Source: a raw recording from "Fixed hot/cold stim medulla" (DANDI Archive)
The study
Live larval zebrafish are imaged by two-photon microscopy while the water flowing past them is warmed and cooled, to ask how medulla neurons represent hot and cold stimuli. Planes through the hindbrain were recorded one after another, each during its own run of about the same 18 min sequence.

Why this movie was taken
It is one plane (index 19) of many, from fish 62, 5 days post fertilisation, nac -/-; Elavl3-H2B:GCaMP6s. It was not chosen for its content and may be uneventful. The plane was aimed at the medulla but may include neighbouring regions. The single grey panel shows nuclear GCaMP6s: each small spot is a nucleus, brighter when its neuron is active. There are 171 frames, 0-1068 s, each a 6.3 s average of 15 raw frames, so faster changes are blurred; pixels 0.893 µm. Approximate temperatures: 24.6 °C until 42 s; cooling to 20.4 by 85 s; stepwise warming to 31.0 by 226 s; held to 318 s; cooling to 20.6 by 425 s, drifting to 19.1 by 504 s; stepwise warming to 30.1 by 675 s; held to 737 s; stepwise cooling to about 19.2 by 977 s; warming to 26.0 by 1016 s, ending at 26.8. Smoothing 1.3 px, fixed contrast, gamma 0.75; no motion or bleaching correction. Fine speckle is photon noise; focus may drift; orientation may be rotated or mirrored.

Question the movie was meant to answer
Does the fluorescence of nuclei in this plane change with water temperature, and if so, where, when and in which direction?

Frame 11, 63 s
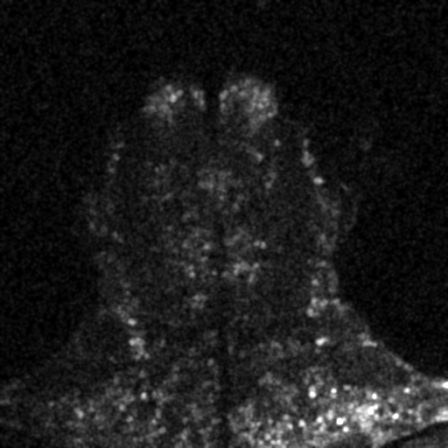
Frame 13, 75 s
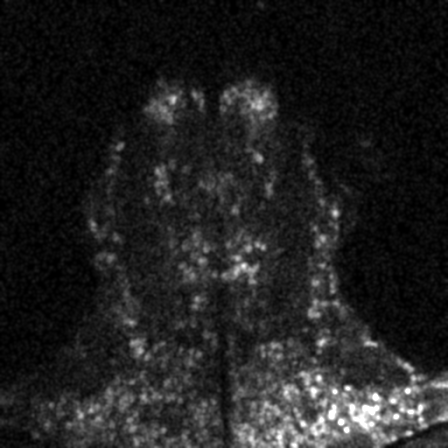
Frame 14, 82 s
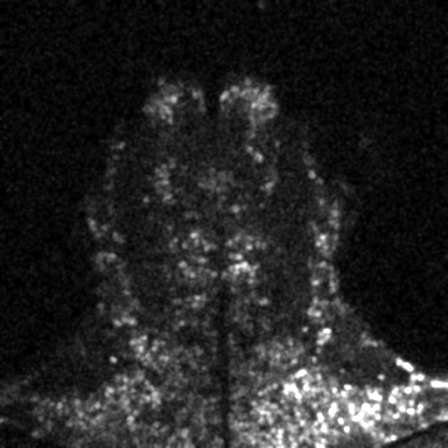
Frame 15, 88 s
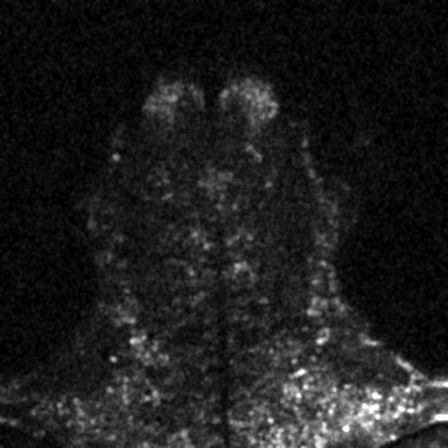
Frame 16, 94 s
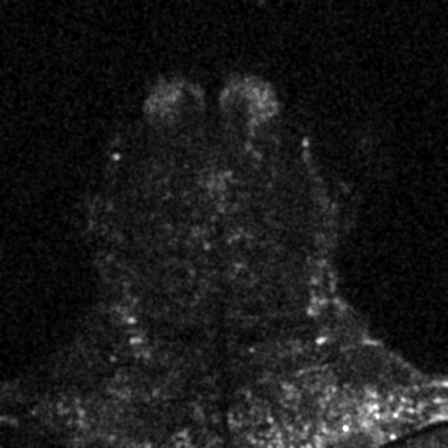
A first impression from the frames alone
Medial cold-activated neurons depend on the direction of temperature change: active at 21-22 °C while cooling, near baseline at the same temperature while warming. Seen: the paired medial nuclei are bright at 63-82, 408-433 and 911-955 s. At matched temperatures during warming (94, 528, 992-1005 s) they are faint or gone. Each surge also collapses while the water is still near its coldest (88 s; 446-452 s). Slow nuclear GCaMP6s decay would leave the cells brighter after the cold, the opposite of what appears. Inference: the cells may combine low temperature with falling temperature, with adaptation, or with active suppression by warming. A smaller remainder lasting to about 508 and 980 s hints at a level component. The main caveat is that the imaging depth also appears to depend on thermal direction (separate finding).

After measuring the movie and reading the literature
Cold-activated fish hindbrain neurons fade during sustained cold
In two young zebrafish, most cold-activated hindbrain nuclei were brighter at the same cool temperature after a long cooling than during the rewarming that followed, largely because their response fades while the water stays cold, which looks like ordinary sensory adaptation though its cause was not tested.

What cannot be tested comes first. There is no red nuclear marker, tail record or temperature reading at the fish, and only two fish were examined. Correcting for depth removes the medial cells' second-cycle difference, so its size there is unsafe.

The observation itself is real. Cold-activated nuclei in this plane are brighter while the water cools through 20.5-22.5 °C than while it warms through the same range. For the 16 medial nuclei the values are 2.09 vs 0.71 and 1.56 vs 0.46 in the two independent cycles. Across the six movies, 1107 of 1254 nuclei selected on the other cycles show this around the long cold. The medial cells are not special: 191 nuclei elsewhere in the plane behave alike.

The proposed cause, direction of change, is only partly supported. In fish 95 the water stays within about 0.3 °C between early and late hold, yet 177 of 208 and 234 of 284 nuclei fade, with constants of 35 and 52 s; they fell faster once the first cold ended (7 and 12 s). A signal for cooling rate that stops, blurred by the indicator, should not fade so slowly. After the brief cold these planes are brighter on warming, not cooling, although that rests on one or two frames. Partial adaptation explains both.

Several results cut against adaptation as the whole story. In fish 62 plane 5, only 114 of 210 nuclei fade. In the main plane the fade is fast (8 s) and compatible with a rate signal. Tuned models with a level-times-rate term beat adaptation in four of six movies, and an assumed 18 s thermometer lag lets level alone match or beat it in four of six. I put adaptation at about 65%.

Could the processing have made it? The 6.3 s averaging and smoothing blur fast events and leave few frames per comparison, but cannot create fading over a minute. The single uncorrected plane is the larger risk: tissue slides with thermal direction and a landmark changes with cooling. Shift and depth terms fail on held-out cycles, and in the fish 95 holds non-cold nuclei brighten while cold ones fade. Bleaching does not explain it, since responses return in cycle 3, though smaller than cycle 2 in five of six movies.

The sharp extra peaks at 75-82 and 434-440 s are shared across the plane; a movement or arousal event is possible but untested.

No source paper was found (ten searches). The nearest paper opened, PMC10624821 in flies, describes cold signals with transient and steady parts. What remains new is a case in larval zebrafish hindbrain, not a principle.

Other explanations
Level x cooling-rate conjunction, about 20%. For: best in the main plane, and in 4 of 6 movies when tuned. Against: slow fade at near-constant temperature in fish 95; after the brief cold both fish 95 planes are higher on warming, though only 1-2 warming frames and slow indicator decay weaken this.
Active suppression by warming, about 5%. For: the residual falls quickly after 509 s. Against: an extra warming term changes fixed-setting R2 by -0.02 to +0.02 without lag; at 12-18 s lag it helps plane 7 by 0.03-0.04.
Focus or tissue shift, about 5% as main cause, but a real contaminant. For: shifts of -2.6 to +2.3 px follow thermal direction; a dome depth proxy peaks during cooling; depth and shift terms fit 54% of medial variance in-sample, and the cycle 2 difference vanishes. Against: held-out R2 is -0.07 vs 0.69 for thermal terms; warm frames of similar proxy read 0.35-0.62 vs 1.25-2.97 (imperfect matches). In fish 95 holds, non-cold nuclei brighten 1.19 and 1.25 fold while cold nuclei fade, which argues against overall dimming.
Thermometer lag, about 5% alone. Leads of 12-18 s raise the level model to 0.55-0.77. Cannot explain fading at nearly constant temperature in fish 95.
Movement or arousal: plausible for the extra peaks at 75-82 and 434-440 s. Synchronous drop at 440 s: 62% of nuclei in the main plane, 14-20% in three planes of the same fish, but 37-43% in fish 95. A 0.7-0.8 px sideways shift accompanies 75-82 s. Cannot tell without a tail record.
Temperature effect on GCaMP brightness: follows temperature, not history, so not the main cause (inference).

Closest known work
Nearest opened: PMC10624821 (passages; Drosophila). Same: it cites cold receptors with persistent temperature-dependent and transient cooling-evoked signals, larval cold neurons with transient and steady parts, and gives an adaptation model. Differs: fly; its own TPN-III result is a rate signal independent of direction. What is left as new is only the case: cold-activated hindbrain nuclei in two larval zebrafish.
PMC10611468 (passages; review of mammalian thermosensory thalamus): cold responses commoner than warm. Differs: passages read do not test this hysteresis.
PMC10957214 (passages; mouse functional ultrasound): changing vs constant temperature as brain states, not cells.
PMC4843090 (opened, no matching passage).
PMC10770330 (abstract only; C. elegans): neurons driven by rapid cooling.
From memory, unchecked leads: Ran 2016 (mouse spinal cooling cells), Haesemeyer 2018 (zebrafish heat cells). Two guessed ids were not in the collection.

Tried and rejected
Registration failed on a library argument, replaced by band-passed cross-correlation. Planes 5 and 7 as a depth ruler: frames always matched their own plane, too coarse for small drift. Warm-activated nuclei as a clock for thermometer lag: broad optimum around 0-12 s, not decisive. Distinct phasic and tonic classes: hold/peak ratio repeats across cycles in 4 of 6 movies (rho 0.46-0.50) but not 2 (0.07, -0.01), and no separate classes are evident. Structural correlation as a focus check in holds: rises in all six (for example 0.60 to 0.76), but it is driven partly by activity and so not decisive. One non-cold group did not stay steady: plane 1, 0.75 to 0.01. Exponential fits in fish 62 were unstable.

